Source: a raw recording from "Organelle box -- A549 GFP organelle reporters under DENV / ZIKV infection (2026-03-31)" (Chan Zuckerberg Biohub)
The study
Live human lung adenocarcinoma A549 cells, each well carrying one GFP-tagged organelle marker, were imaged in 3D on a spinning-disk confocal in two uninfected wells, a Dengue-infected well and a Zika-infected well. The collection allows organelles and cell shape to be compared across these conditions.

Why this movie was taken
It is one of nine TOMM20 fields from the Zika well (D2), not chosen for what it shows. Left: GFP-TOMM20 (mitochondrial outer membrane), a maximum projection that may not span the whole cell depth, shown with gamma 0.7; the brightest parts can saturate. Right: label-free phase of the same field, one plane. There are 4 frames, at 0, 6, 12 and 18 h after the first; filming began a few hours after virus was added, and the dose is not given. Scale 0.352 µm per pixel. No channel reports which cells are infected. Cells can move, divide or detach unseen between frames, and bleaching, drift and focus are uncorrected. Fields of one well may overlap and are not independent replicates.

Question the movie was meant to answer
Do the mitochondrial signal, cell shape or cell number change over 18 h in the Zika well, and does any change differ from that in uninfected or Dengue wells?

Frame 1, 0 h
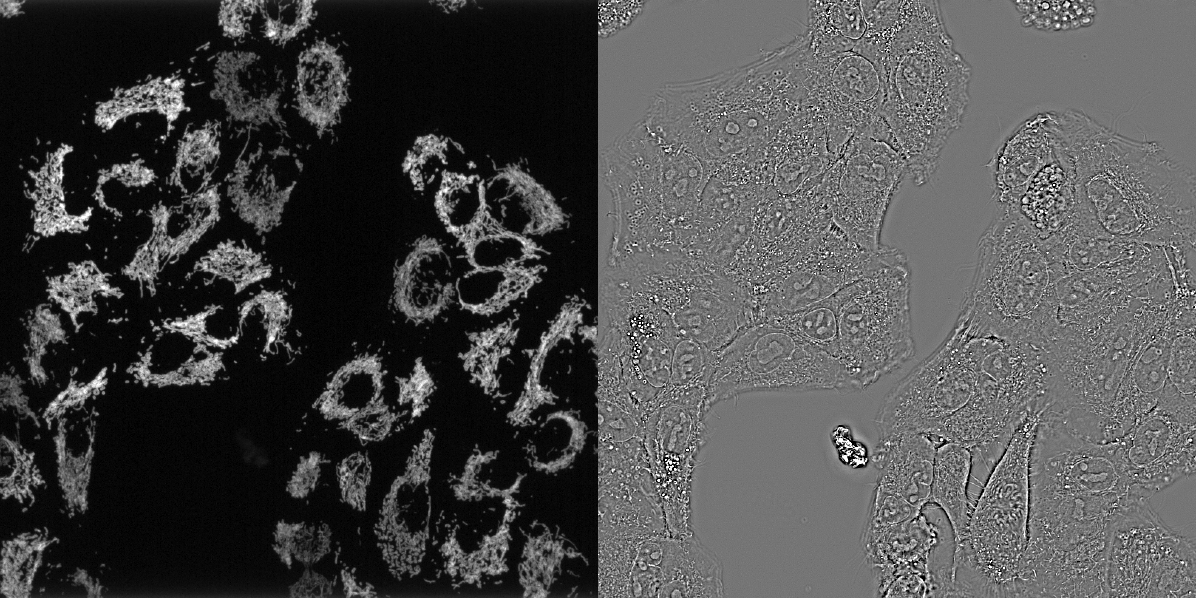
These A549 cells, a lung epithelial cancer line, grow as flat, adherent islands, and GFP-TOMM20 marks a receptor of the protein import complex on the outer mitochondrial membrane. Mitochondria make ATP, constantly fuse and divide, and travel along microtubules. Their outer membrane also carries MAVS, which relays RNA-virus detection to interferon, and the machinery that commits a cell to apoptosis. Zika replicates on ER membranes that contact mitochondria; in other work it fragmented mitochondria in retinal and trophoblast cells but elongated them in a liver line [PMC7381349, PMC10539660]. In A549 cells, RIG-I signalling protected against Zika-induced apoptosis [PMC7349056]. The series asks whether such changes appear here.

At this first time point, islands cover about three quarters of the field. Most cells look well spread and joined, with clear nuclei and nucleoli and broad, thin edges bordering the open gap. Their mitochondria form dense perinuclear networks of short rods and longer tubules, often massed on one side of the nucleus, with scattered single mitochondria farther out. This asymmetry probably reflects ordinary microtubule organization and cell polarity. At the lower margin of the right-hand island, two dim, domed networks joined by a narrow TOMM20 bridge are probably daughters finishing cytokinesis, so the population is likely dividing. Other dim cells probably differ in TOMM20 level or height. A granular body isolated in the gap has almost no TOMM20 signal and is probably a dead remnant. Beaded, granular cells in the islands are not clearly dying: one granular patch overlies a structured mitochondrial ring. Infection cannot be assigned to any cell, and a few hours is early for Zika damage.

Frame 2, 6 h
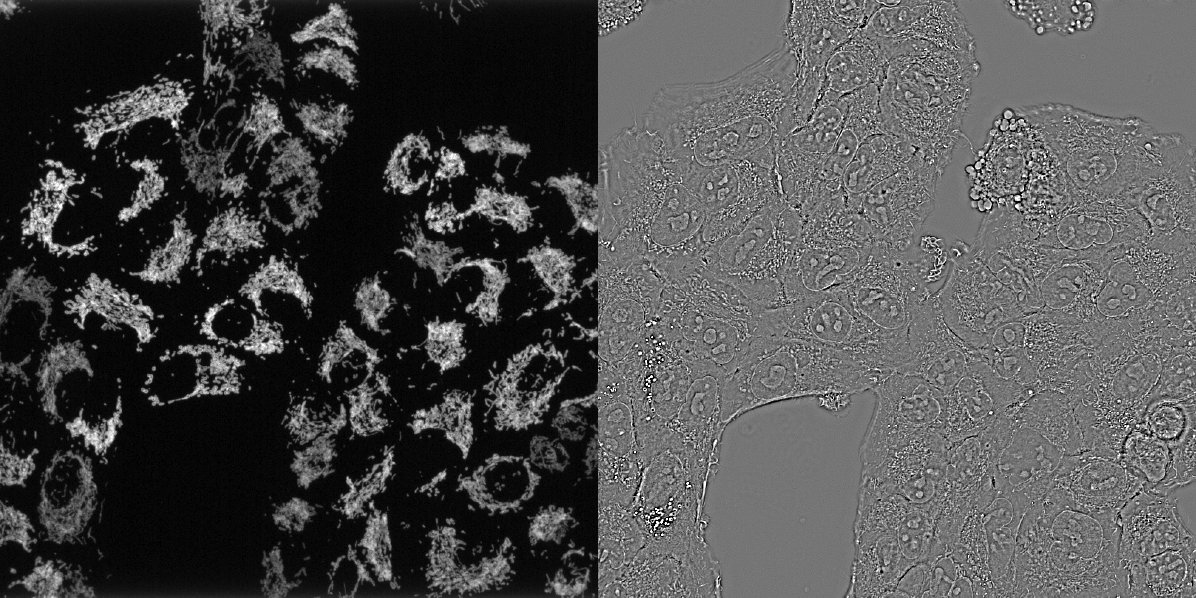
The two A549 islands have spread and migrated until they meet across the middle of the gap, raising cell cover from about 75% to 82% of the field. A notch remains above the junction, and the opening below runs out of view, so it may not be enclosed. Its smooth, arched upper margin suggests a contractile actin edge, though actin is not labelled. More nuclei and separate mitochondrial networks now occupy the right-hand island; division and cells moving in could both contribute. Two adjacent round cells there, with compact, dim TOMM20 signal, are probably daughters just after mitosis, although the division itself was not caught.

Mitochondria have rearranged with their cells: several rings around nuclei are now caps or compact clusters. Some networks look more like short rods than before, but tubules persist, so general fragmentation is not evident. At the right island's upper edge, a cell in the earlier granular region now carries a fringe of bead-like vesicles or blebs. It keeps a visible nucleus inside a structured mitochondrial ring, so it is probably alive. Similar beaded cells with clear nuclei occur in the uninfected wells, so this appearance need not mean injury or infection. The population is still expanding, and nothing here can be assigned specifically to Zika.

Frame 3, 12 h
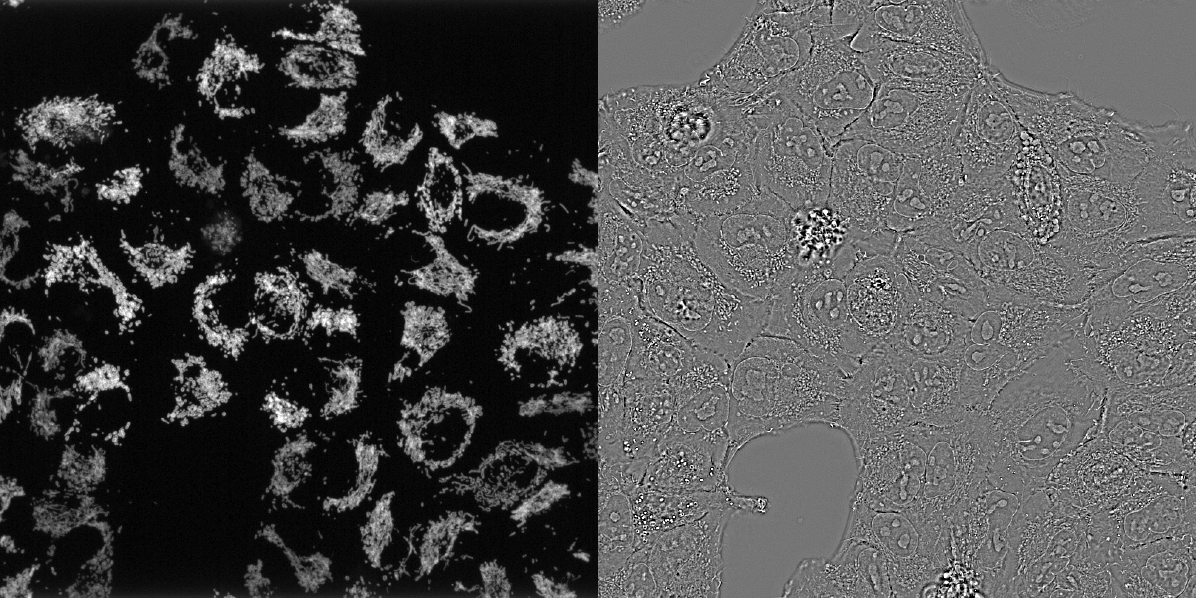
The A549 islands have merged into a nearly continuous sheet covering about 87% of the field: cells now bridge the upper notch, and the visible part of the lower opening has shrunk from about 3,000 to 1,800 square micrometres and become rounder. Spreading and migration, perhaps with division, probably drive this closure. No round pair remains on the right, consistent with daughters respreading.

Mitochondria have shifted in several central cells from rods and tubules to short, thick, often ring-like profiles. Because TOMM20 outlines the outer membrane, these hollow shapes probably represent fragmented, swollen or curled mitochondria. Neighbours keep tubules, and one cell had such profiles at 6 h, so the change is uneven. Zika is one possible cause; crowding, metabolic or imaging stress are others.

A few coarse, granular, rounded bodies now lie within the sheet. The central one and one near the upper-left edge have blurred TOMM20 signal, probably dying cells lifted above their neighbours. Near the earlier beaded cell, a granular, bead-fringed elongated cell retains a mitochondrial ring around its nucleus and looks alive, though identity across the gap is uncertain.

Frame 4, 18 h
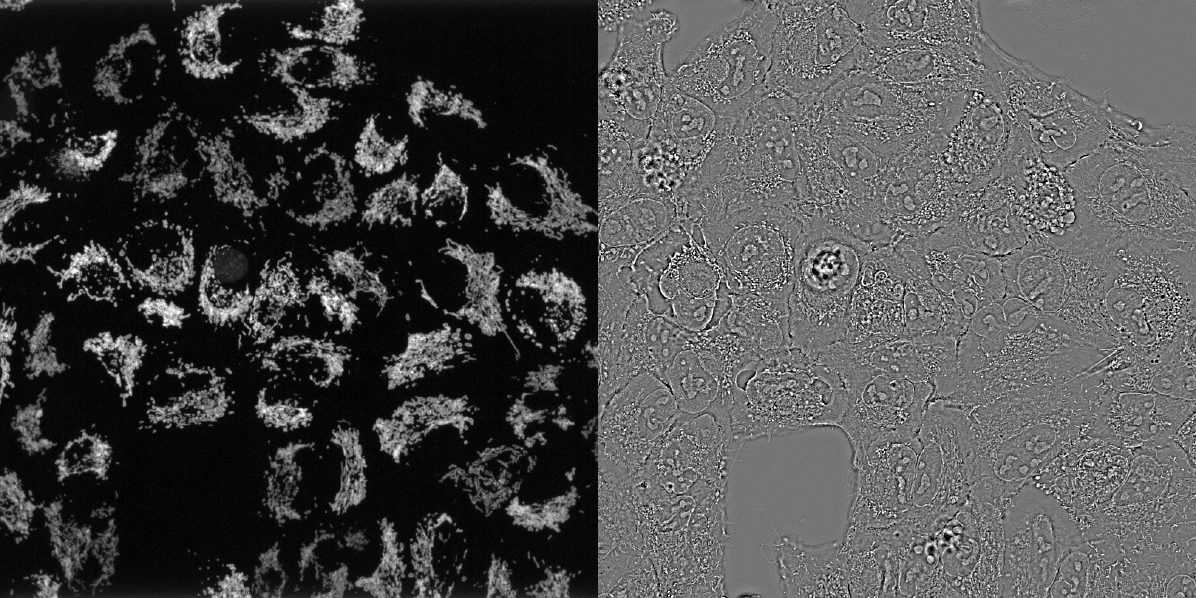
The A549 sheet keeps expanding while scattered cells deteriorate. Cells now cover about 91% of the field and fill more of the upper-left notch, but the lower opening has mostly squared off rather than closed further, so its advance has slowed.

The dying body among the central cells is now probably a rounder, smaller body about 10 µm away. Its blurred, speckled TOMM20 signal has become a dim, nearly even disc about 12 µm across, consistent with lost mitochondrial structure and shrinkage late in death, although its phase texture stays coarse. A neighbour's mitochondria curve around it, but the cell there already held a similar crescent beside its own nucleus at 12 h. The body may therefore simply lie over that nucleus; engulfment remains possible. Coarse bodies with blurred or dim TOMM20 signal also lie at the upper left and near the lower edge. To the left of centre, a cell's margin has drawn inward, leaving narrow spaces beside its neighbours. The beaded, granular cell on the right appears rounder, with its mitochondrial ring reduced to a compact network; this may be a shape change rather than injury.

Short rods and rings are now common, yet several cells retain or show clearer tubules, so the shift is uneven. Isolated mitochondria also become less elongated in uninfected fields over the same hours. Zika could contribute to the deaths, but without infection labels, crowding, imaging stress and ordinary turnover remain alternatives.

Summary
A549 cells grow as a cohesive epithelial sheet that advances by spreading, migrating and dividing. Their mitochondria move along microtubules and are remodelled by fusion and fission; GFP-TOMM20 reports the outer membrane. At 0 h, flat islands bordered an open gap, most cells held dense perinuclear networks of rods and tubules, and one pair was probably finishing cytokinesis. By 6 h the islands had met, and two adjacent round cells were probably recent daughters. By 12 h the sheet was nearly continuous, while mitochondria in several central cells had become short, thick and ring-like. By 18 h cells covered about 91% of the field, up from 75%, although the lower opening had squared off with little further closure. Rods and rings were common beside clear tubules, so the shift remained uneven.

A few cells deteriorated within this growing sheet. A granular body at 12 h, with blurred TOMM20 signal, probably became the smaller body with a dim, even TOMM20 disc at 18 h. Population expansion outweighed visible loss, and no widespread cell killing occurred in this field.

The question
The movie answers partly. Within this Zika-well field, mitochondrial organization changes with cell position and shape (0 to 6 h), and several cells acquire hollow, short profiles (12 h), with tubules still present at 18 h. Cell shape shifts from spread island margins to a more crowded sheet, with coarse, blurred bodies clearest at 12 and 18 h. Separate mitochondrial networks increase by roughly a third by an approximate count, although migration contributes. Overall TOMM20 intensity cannot be compared safely because of saturation, bleaching and focus.

A limited comparison with two uninfected fields, one Dengue field and two other Zika fields shows no Zika-specific change. Cell cover and network number rise in all six. Isolated mitochondria become less elongated in all six at two of three detection thresholds, but the measure is weak and crowding differs. Beaded, granular cells also occur in both uninfected wells. With few fields, one well per condition and two uninfected wells, and no infection label, a smaller effect cannot be excluded.

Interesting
1. *Mitochondria curving beside dying bodies.* At 18 h a TOMM20 crescent partly surrounds the central body, and another lies beside a blurred body at upper left. Engulfment could move viral material between cells, but the central crescent existed at 12 h beside its own nucleus, and the other borders a neighbour's nucleus. Overlap is therefore likelier and confidence in engulfment is low. Membrane labels, full z-stacks and a pH-sensitive corpse dye would test it.

2. *Patchy hollow mitochondria.* The profiles at 12 h could mark swelling, curling or fission, and tubules in several cells at 18 h leave reversibility possible. In retinal cells, Zika raised the share with fragmented mitochondria by 48 h [PMC7381349], but shortening here also occurs without virus. I am moderately sure of the shapes, not of their cause or recovery. Frequent imaging with matrix and membrane-potential markers, then staining for viral antigen, in infected and uninfected wells at matched density, would separate these.

3. *Beaded cells with intact mitochondria.* The bead-fringed cell at 6 h, and the granular cell nearby at 12 and 18 h, keep structured TOMM20 signal; the first two also show a nucleus. Zika can cause ER-derived vacuoles [PMC6971992], yet similar beaded cells in uninfected wells make an ordinary state of these cells likelier. Confidence is moderate that the appearance is not Zika-specific, and low about what the beads are. ER, lipid, caspase and viral-protein markers with tracking would test it.

